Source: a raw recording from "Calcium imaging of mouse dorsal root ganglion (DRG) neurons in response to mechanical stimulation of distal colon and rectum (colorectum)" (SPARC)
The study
The authors record colorectal sensory neurons in thoracolumbar and lumbosacral DRGs during mechanical and chemical stimulation of the attached distal colon and rectum, to characterise their chemosensitivity and map their locations.

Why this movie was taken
It is one of many routine recordings, not chosen for its content. It shows the T13 ganglion of mouse 20200321 (male, 23 weeks, zymosan group), live ex vivo and still connected to the colorectum. VGLUT2-Cre neurons express GCaMP6f, brighter when calcium rises; widefield. The stimulus, read from the file name, is probably graded distension (15 to 60 mmHg); onset times are not recorded. Only a small share of the neurons serve the colon. Top: fluorescence as deposited, reduced in size. Bottom: the same field aligned, showing each spot's rise over baseline relative to its surroundings (black none, white 4%), lightly smoothed in space and time. It hides field-wide changes; focus shifts, movement or debris can light it up, and rings or crescents appearing when tissue shifts are probably dust. 175 frames, one in 12 kept, cover about 35 s (timed from this mouse's other recordings), so brief events can be missed. Scale not recorded.

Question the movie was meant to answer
Do any neurons in this ganglion change their calcium signal during the stimulus, and if so where and when?

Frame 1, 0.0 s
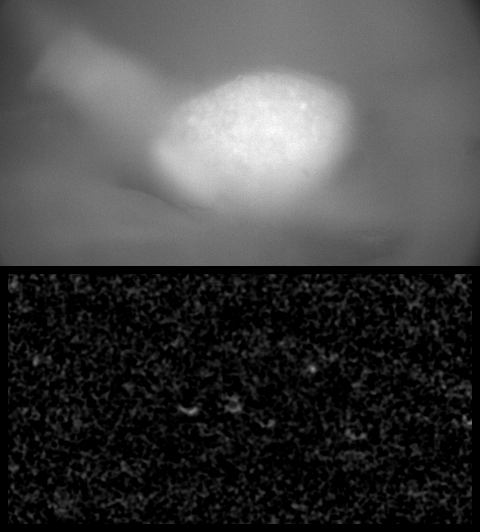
The T13 dorsal root ganglion is at rest or nearly so, with no group of neurons clearly active. It is the bright oval swelling, packed with sensory cell bodies; the paler trunk leaving one end is probably its spinal nerve or root. Each neuron is pseudounipolar, sending one axon branch to the periphery and another toward the spinal cord. In colonic afferents, wall stretch opens mechanosensitive channels in the endings. The resulting spikes travel to the ganglion, and if they invade the soma, calcium enters through voltage-gated channels and brightens GCaMP6f. The distension probably applied here tests which VGLUT2-lineage neurons do this; zymosan, used elsewhere to inflame the colon and sensitise its afferents, may alter how readily they respond.

Resting GCaMP6f makes the whole ganglion glow, with somata visible as fine mottling and out-of-focus cells adding haze. One compact soma, toward the end away from the trunk, stands out at rest. The faint spot in the change map is not this cell: it lies about one cell diameter farther out, so it is probably a smaller neighbour with slightly raised calcium. The crescents and broken ring nearby are probably dust. Few T13 neurons serve the colon, so any response should be sparse.

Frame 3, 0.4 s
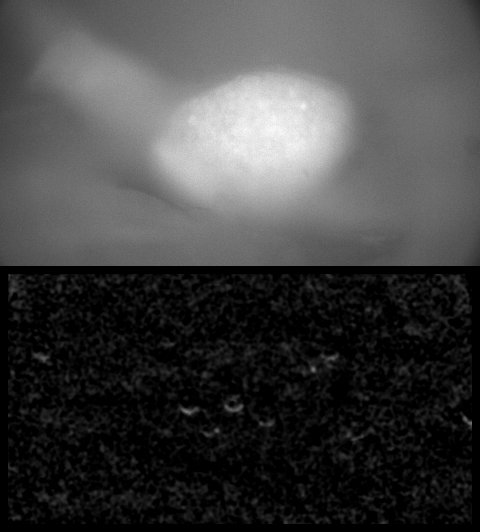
The ganglion stays quiet over these 0.4 s: no soma brightens, so there is no sign yet of a spike volley from the colon reaching the cell bodies. GCaMP6f normally rises within tens to hundreds of milliseconds of a spike burst, so a strongly firing, in-focus neuron should have begun to show. Either the stimulus has not started, or the responding afferents are too weakly driven, too deep or absent here.

The small cell beside the bright resting soma keeps a faint spot in the change map that is, if anything, slightly weaker by 0.4 s. Calcium still being cleared from spikes fired before the recording began would look like this; a steadily raised resting level is also possible. The bright soma itself does not change. The dust crescents look sharper only because the first frame is noisier; the tissue does not move, so movement is not a concern here.

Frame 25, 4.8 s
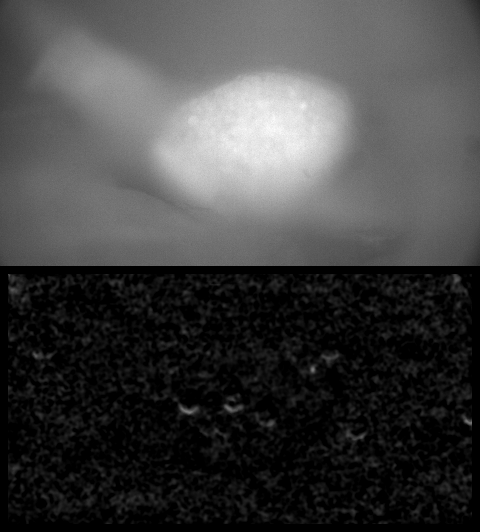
Three neurons become briefly active in these 4.4 s, before any visible disturbance of the tissue. First, the small soma beside the bright resting cell dims to about 2.2 s, then jumps within roughly half a second, gaining about 1.6% of its local fluorescence by 2.8 s, and decays smoothly. Fast entry through voltage-gated channels followed by slower extrusion and buffering is what a short spike burst gives. The ganglion does not shift at all while this happens and the dust crescents hold steady, so movement cannot explain it.

Second, two somata brighten together from about 3.4 s: a blurred, probably deeper one between the middle of the ganglion and the end away from the trunk, peaking near 3.8 s at about 1.5%, and another near the middle, which gains a similar amount but is fainter in the change map. Both have partly decayed by 4.8 s. Their near-synchrony could reflect a shared input or coupling, or chance. With the ganglion still and no sign of a stimulus, spontaneous firing is the simplest explanation for all three.

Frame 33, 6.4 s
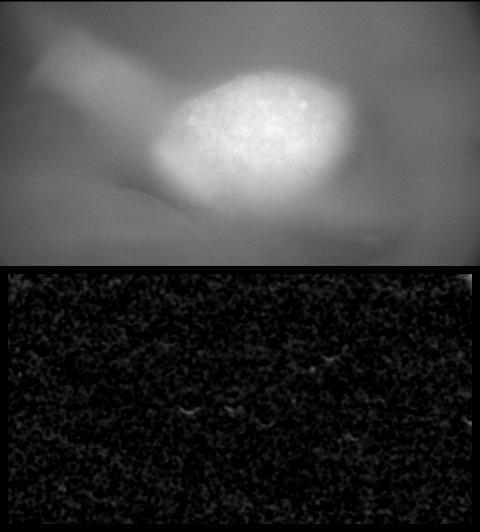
The small soma beside the bright resting cell goes on clearing calcium, and the two somata active before fire weakly again. The small cell's signal falls smoothly by about a third of its remaining height over each second, as expected when pumps and buffers act after a burst; the fall began while the tissue was still, so movement is not its cause.

The soma near the middle of the ganglion brightens again from about 5.4 s and peaks near 6.0 s, gaining roughly 1%. The blurred soma between it and the end away from the trunk shows a much smaller rise at 5.6 to 5.8 s. Repetition at the same places makes both more convincing as neurons. Each rise is small and brief, so a few spikes are enough to explain it.

The ganglion begins to shift at about 6.2 s, and the dust crescents weaken as it does. The weak rises come before this, so they are neither caused by the shift nor a response to whatever produced it.

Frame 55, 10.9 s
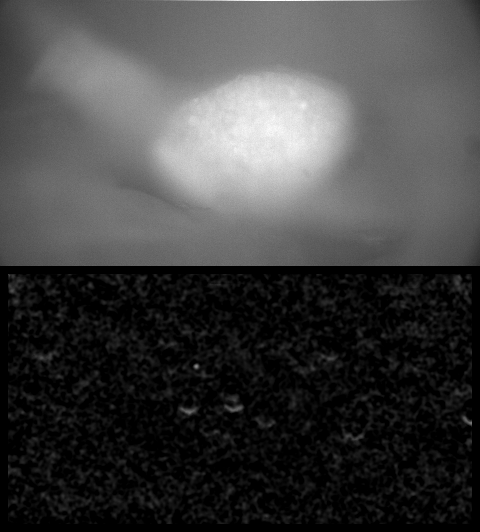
Two neighbouring neurons fire between the ganglion's middle and the end away from the trunk. One is the blurred soma that was active earlier; both rise from about 6.6 s, reaching about 1% near 7.6 s in the weaker cell and 2.4% near 8.0 s in the stronger, which has a second small rise near 9.8 s. Both are almost back down by 10.9 s. A fast rise and slower decay fit spike bursts whose calcium is then cleared, and the blur suggests slightly deep somata.

The ganglion is displaced by about 1% of its length from 6.2 to 10.6 s and then returns. That is close to the 5 s pressure steps this laboratory has used (PMC6513768), so the distending colon may be pulling on its nerves. The pair rises after the shift is complete and while position is constant, so movement does not create the signal. A first distension step could have driven them, but the stronger cell was already firing before the shift.

A separate sharp point at the trunk-side margin brightens from 8.4 s to about 10 s and fades from 10.5 s. Its total light increases and the surrounding cells keep their sharpness, so calcium in a small cell or process explains it better than focus.

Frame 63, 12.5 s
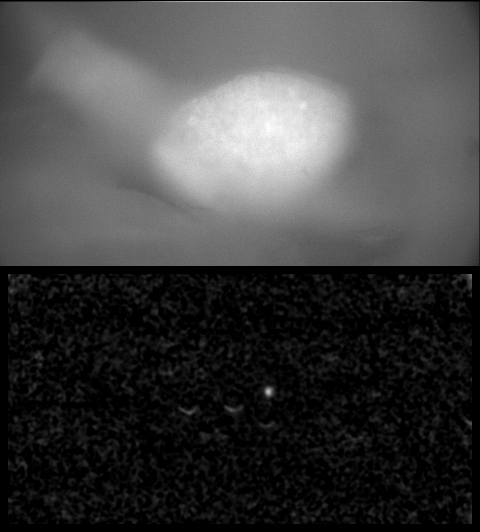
The neuron near the middle of the ganglion, which had given only small brief rises, now becomes strongly active. Its compact spot is faint at 11.3 to 11.5 s and brightens steadily to 12.5 s, matching a small bright cell body in the fluorescence. Most of the climb, about 2% of local fluorescence on top of what earlier rises left, takes place while the tissue is back at its rest position, so movement does not explain it. A climb over about a second suggests repeated spikes whose calcium entry through voltage-gated channels outpaces clearance, although temporal smoothing stretches the rise. Its sharper outline than the earlier pair suggests a soma nearer focus.

The ganglion starts to shift again only at 12.3 to 12.5 s, which is why the dust crescents weaken. If these shifts mark distension, the neuron began firing between steps, which favours spontaneous activity over a colonic afferent crossing its threshold.

The earlier pair stays quiet. The point at the margin near the trunk fades smoothly and is almost gone by 11.9 s, as calcium clearance after a brief burst would look.

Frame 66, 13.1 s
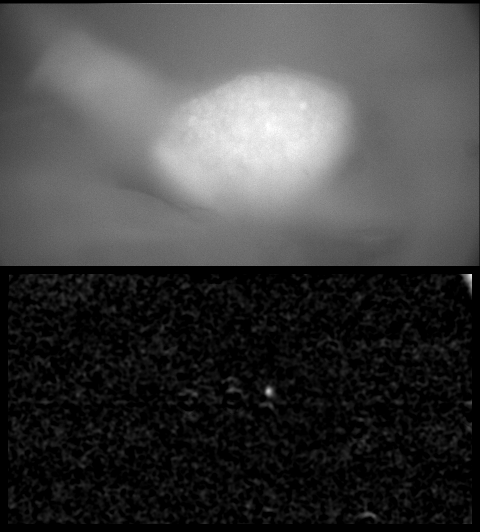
The neuron near the middle of the ganglion holds its calcium high, so its response has moved from a climb into a plateau. Its spot stays about as bright from 12.5 to 13.1 s, with no clear decay. Continued spiking, with calcium entry roughly balancing extrusion and buffering, would explain this, but 0.6 s is short, and slow GCaMP6f decay plus temporal smoothing could also keep the signal up after firing stops.

The tissue shifts as the plateau forms: the dust crescents flip from one side to the other, while the spot stays fixed on the same soma. That strengthens the case for a real calcium rise. This is the second such shift, starting about 6 s after the first, and it could be the distending colon tugging on its attached nerves. The climb was already largely complete when the shift began, so the shift cannot have started it. A faint thin line beside the soma appears together with the crescents, so it is probably dust rather than its axon.

No other soma joins, and the earlier pair stays quiet.

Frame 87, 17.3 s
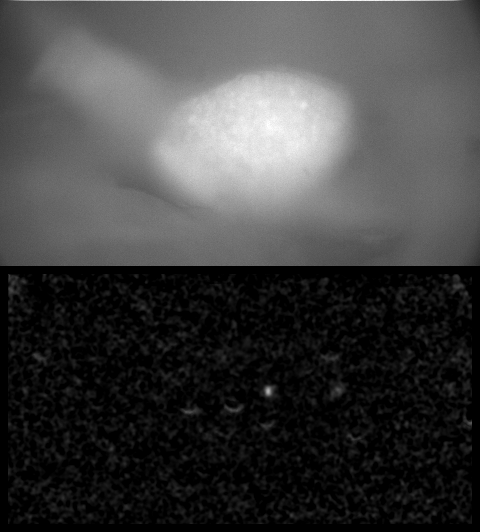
The neuron near the middle of the ganglion keeps its calcium high for another 4 s, at about 4% above its level at the start of the recording, so its response is now clearly sustained. Calcium from a single burst would have largely cleared by now, so repeated spiking probably keeps it entering. It is only slightly dimmer by 17.3 s, which could be early adaptation or the simultaneous tissue shift.

A second neuron joins near the margin at the end away from the trunk. Its broad, weak patch begins to rise at about 14.2 s and reaches roughly 1% above its preceding level by 17 s. It grows while the tissue is displaced by a near-constant amount and stays in place when the dust crescents flip, so a deep, out-of-focus soma fits better than movement.

The ganglion is displaced from 12.3 to 17.2 s, about twice as far as the first time. Two shifts of 4 to 5 s, separated by a rest and increasing in size, are what graded pressure steps pulling on the nerves would give. The second neuron starts almost 2 s into this shift, so the timing does not show that stretch drives it.

The tiny point near the trunk-side margin brightens again at 13.3 to 14.7 s and has nearly gone by 15.3 s, again like a brief calcium rise.

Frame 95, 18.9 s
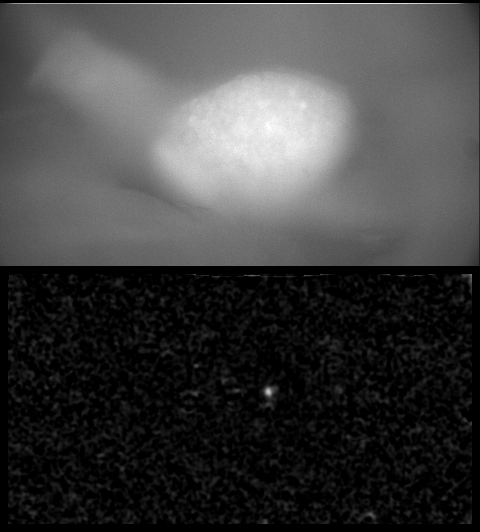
The neuron near the middle of the ganglion stays active, its calcium high for more than 6 s since the main climb began. The tissue has returned to its rest position and stays there until about 18.8 s, yet the soma keeps nearly nine tenths of its earlier signal. Its rise therefore does not depend on tissue position. If the shifts mark distension steps, this neuron also keeps firing through the release between them. Calcium in another soma here fell by half in under 2 s, so the firing has probably not paused. That argues against an afferent simply following wall stretch and fits ongoing spontaneous firing, though after-discharge is possible.

The second neuron, near the margin away from the trunk, begins to weaken from about 17.9 s and is dim by 18.9 s. It starts fading while the crescents are still strong, so falling activity followed by calcium clearance is likelier than movement. Its response looks like a burst of a few seconds, not a plateau.

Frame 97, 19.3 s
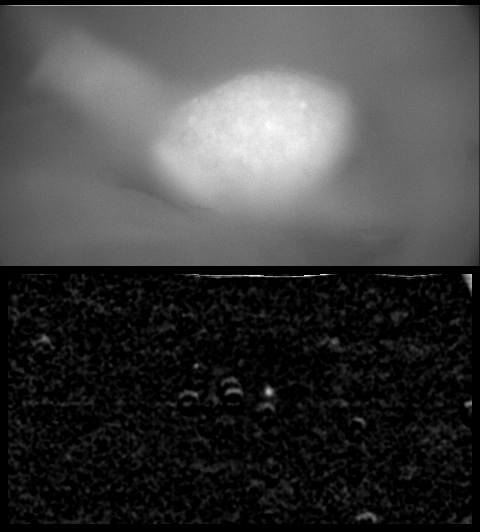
The neuron near the middle of the ganglion stays active, with its calcium still high about 7 s after the main climb began. Its spot is similar at 18.9 and 19.1 s and perhaps slightly dimmer at 19.3 s. That dip coincides with another tissue shift, seen as dust crescents returning both inside and beyond the ganglion, so it is not good evidence that firing is slowing. This third shift begins about 6 s after the second and already exceeds it, as the next step of a graded distension would. The neuron was active well before it, so the shift cannot be what started its firing.

The second neuron, near the margin away from the trunk, is hard to distinguish by 19.3 s, and it does not rise as the shift begins. A faint patch elsewhere along that margin appears with the crescents, as does one outside the ganglion, so movement explains it better than recruitment.

The tiny point near the trunk-side margin is brightening again and matches a small bright body in the fluorescence. The rise began just before the shift, so a small cell or process admitting calcium remains the better reading.

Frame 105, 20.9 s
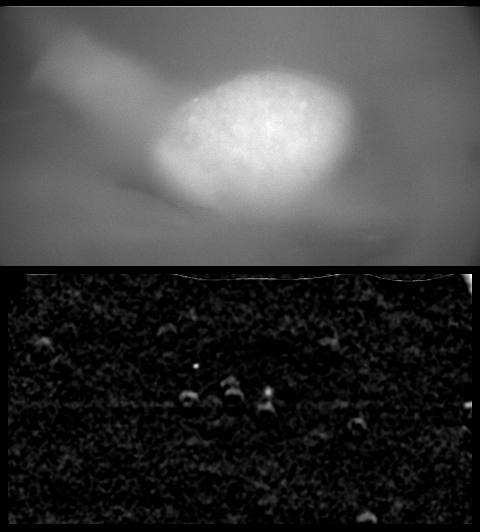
The neuron near the middle of the ganglion is still active, its calcium raised for roughly 9 s since the main climb began. Its spot holds to about 20.3 s, then looks slightly dimmer and narrower by 20.9 s. Firing may be slowing, but the dust crescent beside it strengthens, so the tissue shift could explain so small a drop.

The tiny point at the trunk-side margin brightens from about 2.5% to 4.5% of its local fluorescence and is the sharpest spot in the change map by 20.9 s. If it were merely coming into focus, its light would be gathered from its surroundings; instead the total light there has risen with each brightening, with no gain in sharpness in the cells beside it. Calcium entering a small superficial cell or a neuronal process therefore fits best. It is about half the diameter of the active soma, so what it is remains uncertain.

No other soma clearly joins; the second neuron, near the margin away from the trunk, stays low. Activity remains sparse even though the ganglion is now displaced by about 3% of its length.

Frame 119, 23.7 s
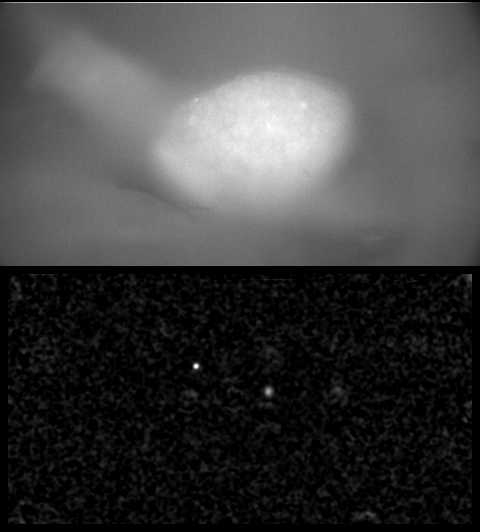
The neuron near the middle of the ganglion remains active, its calcium raised for about 12 s since the main climb began. Its spot holds through 23.7 s and stays round and distinct when the dust crescents nearly vanish, so the narrowing noted at 20.9 s was more likely tissue movement than slowing firing. Continued spiking still fits best.

The second neuron, near the margin away from the trunk, fires again. Its patch rises from about 21.3 s, gains roughly 0.7% by 22 s, and persists to 23.7 s. The tissue stays within a narrow range of positions while it rises, so a deep, out-of-focus soma is much likelier than movement. Recurrence in the same place makes it convincing as an intermittently firing neuron. It starts more than 2 s after the third shift began, so stretch is not an obvious trigger.

The third shift lasts from about 18.8 to 23.7 s, again close to 5 s and larger than the second.

The tiny trunk-side point dips near 21.5 s and again near 22.7 s, then brightens to 23.7 s. The second dip coincides with a small change in displacement, so position may contribute; brief pauses in firing are also possible in so small a structure.

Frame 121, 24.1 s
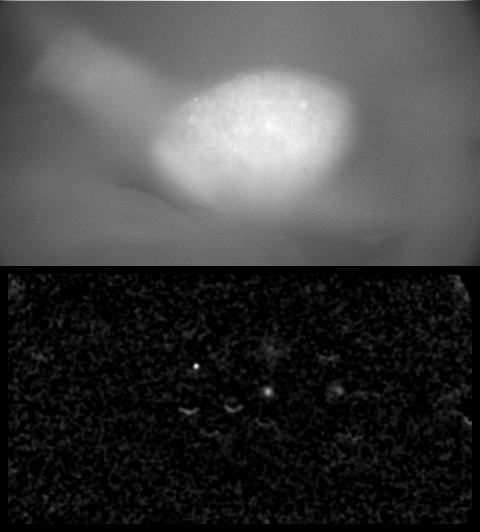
The second neuron, near the margin away from the trunk, stays active and looks slightly stronger over these 0.4 s. Its broad patch, faint at 23.7 s, gains a brighter core by 24.1 s. A deep soma whose spikes add calcium faster than it is cleared would look like this. However, the dust crescents return by 23.9 s, and the patch briefly looks like a lopsided ring, so the tissue shift probably contributes to the gain. Its rise before that shift remains the better evidence for firing.

The tissue is settling back to its rest position, probably as the third pressure step ends. The neuron near the middle of the ganglion keeps its calcium high through this return, consistent with continued spiking that does not follow the displacement. A very diffuse patch between it and the nearest margin becomes a little clearer by 24.1 s. It could be another deep soma, but it emerges as the tissue returns and is too weak to count as recruited.

The trunk-side point dims only slightly as the tissue moves, which says little about its cause.

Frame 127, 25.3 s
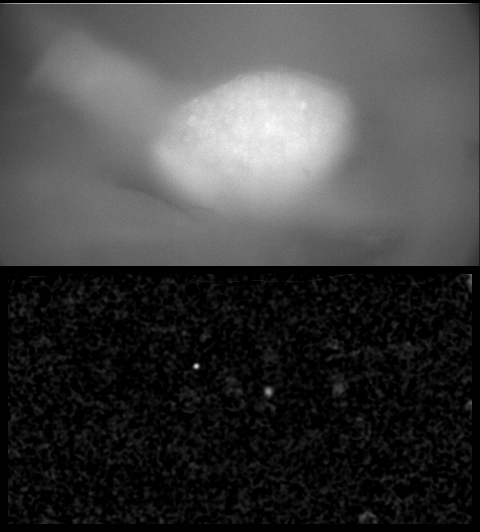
The neuron near the middle of the ganglion keeps its calcium raised, now about 13 s after the main climb began. The tissue is at rest for about a second, yet the soma still stands about 3.5% above its level at the start of the recording. This is the second rest between shifts that its firing has bridged, so if the shifts are distension steps, it does not switch off when pressure is released.

The second neuron, near the margin away from the trunk, holds its raised signal to about 25 s and then softens to a weak, broad patch at 25.3 s as the tissue starts to move again. A deep, moderately active soma still fits.

The very diffuse patch between the middle neuron and its nearest margin is strongest near 24.7 s and mostly gone by 25.3 s. Calcium clearing in a deep soma could do this, but the patch comes and goes with the rest position and the whole ganglion looks a little sharper then, so focus is likelier.

The trunk-side point peaks near 24.7 s, then loses about a third of its signal by 25.3 s, most of it before the tissue moves, as a fading burst would.

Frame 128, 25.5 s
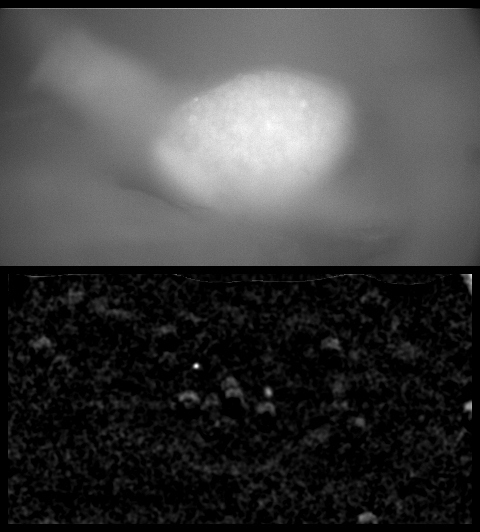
The neuron near the middle of the ganglion keeps its calcium raised, but no new neuron is convincingly recruited in these 0.2 s. Its spot stays on the same soma, only slightly narrower, while dust crescents reappear across and beyond the ganglion. The ganglion makes its largest jump so far, probably the start of a fourth and stronger distension step. So brief an interval and a simultaneous shift give no good evidence that its firing has changed, and continued spiking still fits.

The second neuron, near the margin away from the trunk, weakens a little as the tissue moves. Calcium clearance would rarely be this quick in a soma, so the shift probably hides part of its signal. Faint new patches near the bright resting soma and along the far margin arrive with the crescents, so movement explains them better than spiking.

The trunk-side point stays strong through the jump, so its signal does not depend on the tissue lying in one position.

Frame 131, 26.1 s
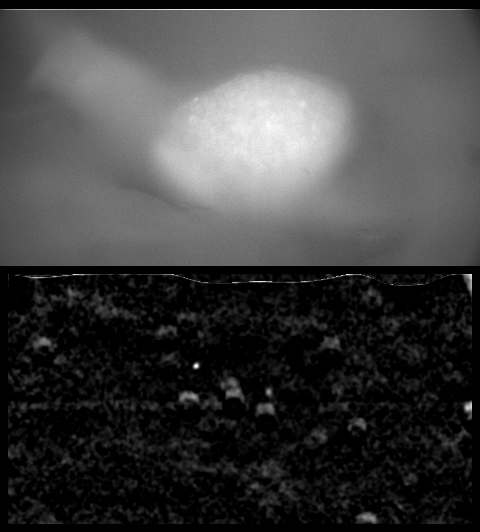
The neuron near the middle of the ganglion looks weaker in the change map, but its firing has probably not yet slowed. Its spot dims and shrinks from 25.5 to 26.1 s while staying on the same soma. Over the same time the soma's own fluorescence, compared with tissue on the side away from the nearby dust, holds at about 3.5% above its starting level. The dust crescents strengthen throughout, including the one beside this soma, so the tissue shift accounts for most of the apparent dimming. Calcium entry therefore still roughly balances clearance, about 14 s after the main climb began.

No new neuron is clearly recruited, although the ganglion is now displaced farther than in any earlier shift, by about 4 to 5% of its length. The second neuron, near the margin away from the trunk, stays moderately raised beneath the movement. A patch along the far margin becomes clearer but looks partly ring-like, favouring movement.

The trunk-side point barely changes as displacement grows, consistent with calcium still raised in a small cell or process.

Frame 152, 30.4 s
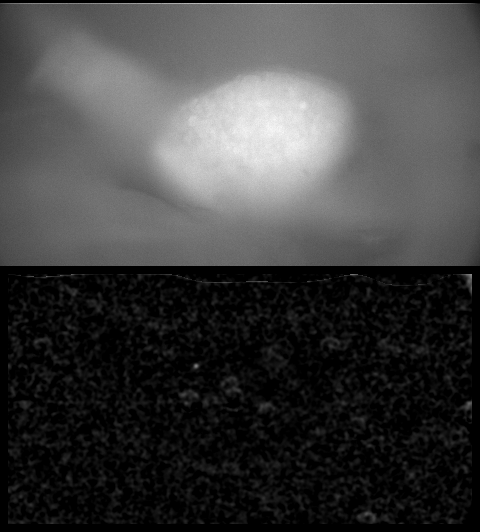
The neuron near the middle of the ganglion has probably stopped firing, or nearly so, ending a main response of roughly 15 s. Its spot weakens from about 26.3 s, is faint by 28 s and is lost by 29.0 s; the soma falls from about 3.5% to below 2% above its starting level by 29 to 30 s. It does not reappear when the tissue shifts back at 30.2 to 30.4 s and the dust crescents nearly vanish. As spiking waned, pumps and buffers would clear calcium faster than it entered. The decline starts and runs through while the ganglion is held at its greatest displacement, about 5% of its length from 25.2 to 30.3 s. If that is the strongest distension step, firing stopped during the stimulus and not at its release, so the end of a spontaneous bout, or adaptation, explains it better than loss of stretch.

The second neuron, near the margin away from the trunk, stays raised to about 28 s and then declines. A very faint patch between the middle soma and its nearest margin at 30.4 s barely exceeds noise.

The trunk-side point fades by 27.4 s, flashes near 28.0 s and weakly reappears at 30.4 s. The 28 s flash occurs at constant displacement, so sideways movement does not explain it.

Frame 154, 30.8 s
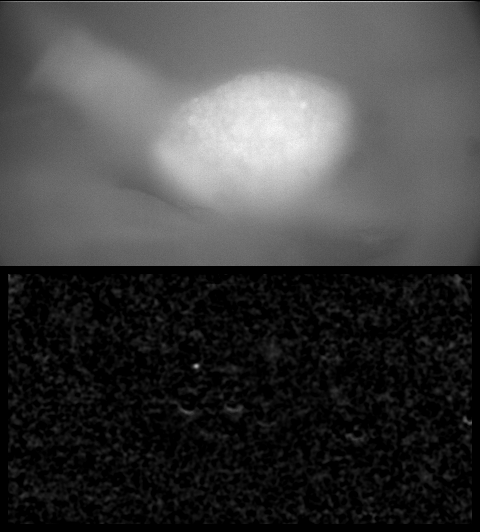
The neuron near the middle of the ganglion stays quiet over these 0.4 s, which supports the view that its response has ended. The tissue moves again, and the dust crescents switch sides by 30.6 s, yet no compact spot returns at its soma. The signal is therefore absent in both tissue positions, as expected if spiking has largely stopped; the soma is still slightly brighter than in the first seconds, so clearance may not be complete. Because the fall came before this return, release of distension cannot have caused it.

The very faint patch between this soma and its nearest margin becomes a little clearer as the tissue returns. A similar patch appeared the last time the tissue came back to rest, so a change in focus or position is likelier than firing.

The trunk-side point brightens by 30.6 s and holds at 30.8 s. This coincides with the tissue movement, so position may contribute here, although its earlier rises at constant displacement favour another brief calcium rise.

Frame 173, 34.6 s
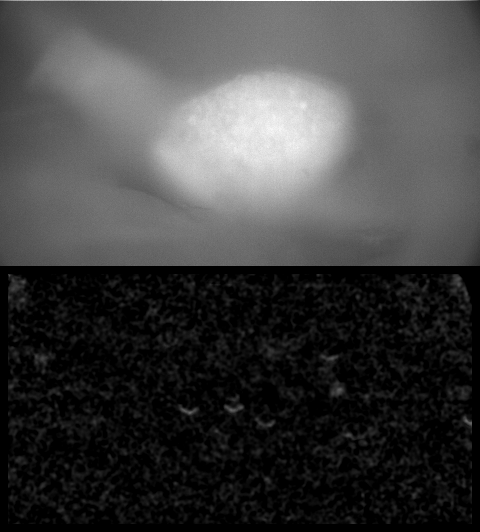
The second neuron, near the margin at the end away from the trunk, fires again as the recording nears its end. Its patch sinks to its lowest at about 33 s, climbs from 33.5 s, and gains roughly 1% of local fluorescence by 34.6 s. The tissue has been back at its rest position since about 31.6 s and the dust crescents stay nearly constant, so movement explains it poorly. This is the third rise at the same place, which makes an intermittently active, slightly deep soma convincing. It also comes about 3 s after the last shift ended. If the shifts mark distension, the stretch was over, which favours spontaneous firing, although a delayed after-discharge cannot be excluded.

The neuron near the middle shows no renewed response, and its calcium continues to drift down toward its starting level. The diffuse patch between it and the nearest margin lingers without growing, so it remains doubtful as a response.

The trunk-side point fades gradually over 1 to 2 s and is essentially gone by 32.2 s, a time course that suits calcium clearance.

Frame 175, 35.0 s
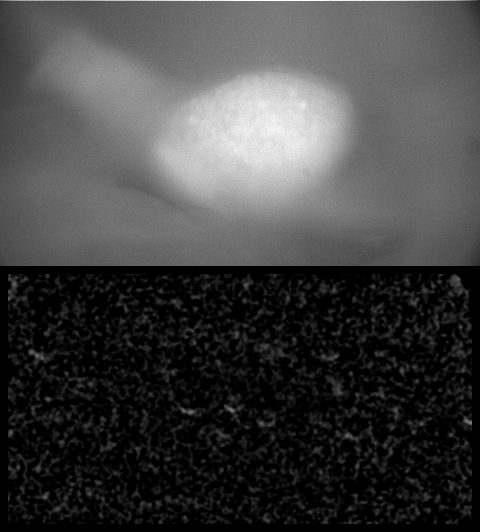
The second neuron, near the margin at the end away from the trunk, is still active when the recording ends. Its patch holds at 34.8 s and looks more diffuse at 35.0 s, but the dust crescents fade too and background noise rises across the whole field, probably because the smoothing has fewer frames to average at the end. Its fluorescence has not clearly fallen, so there is no evidence that firing has stopped, and the decay of this rise is not seen.

The neuron near the middle stays quiet. Its main response of roughly 15 s, from near 11.5 s, does not recur. It was the strongest calcium rise here but not the only one: a small soma fired near 2.6 s, the two neighbouring somata near 7 to 8 s, one of them also near 3.8 s, and the second neuron three times. None of these held its calcium up with each shift of the ganglion and dropped it in the rests between, as an afferent driven by repeated distension should. Spontaneous firing therefore explains the activity better than stretch, though pressure itself was not recorded.

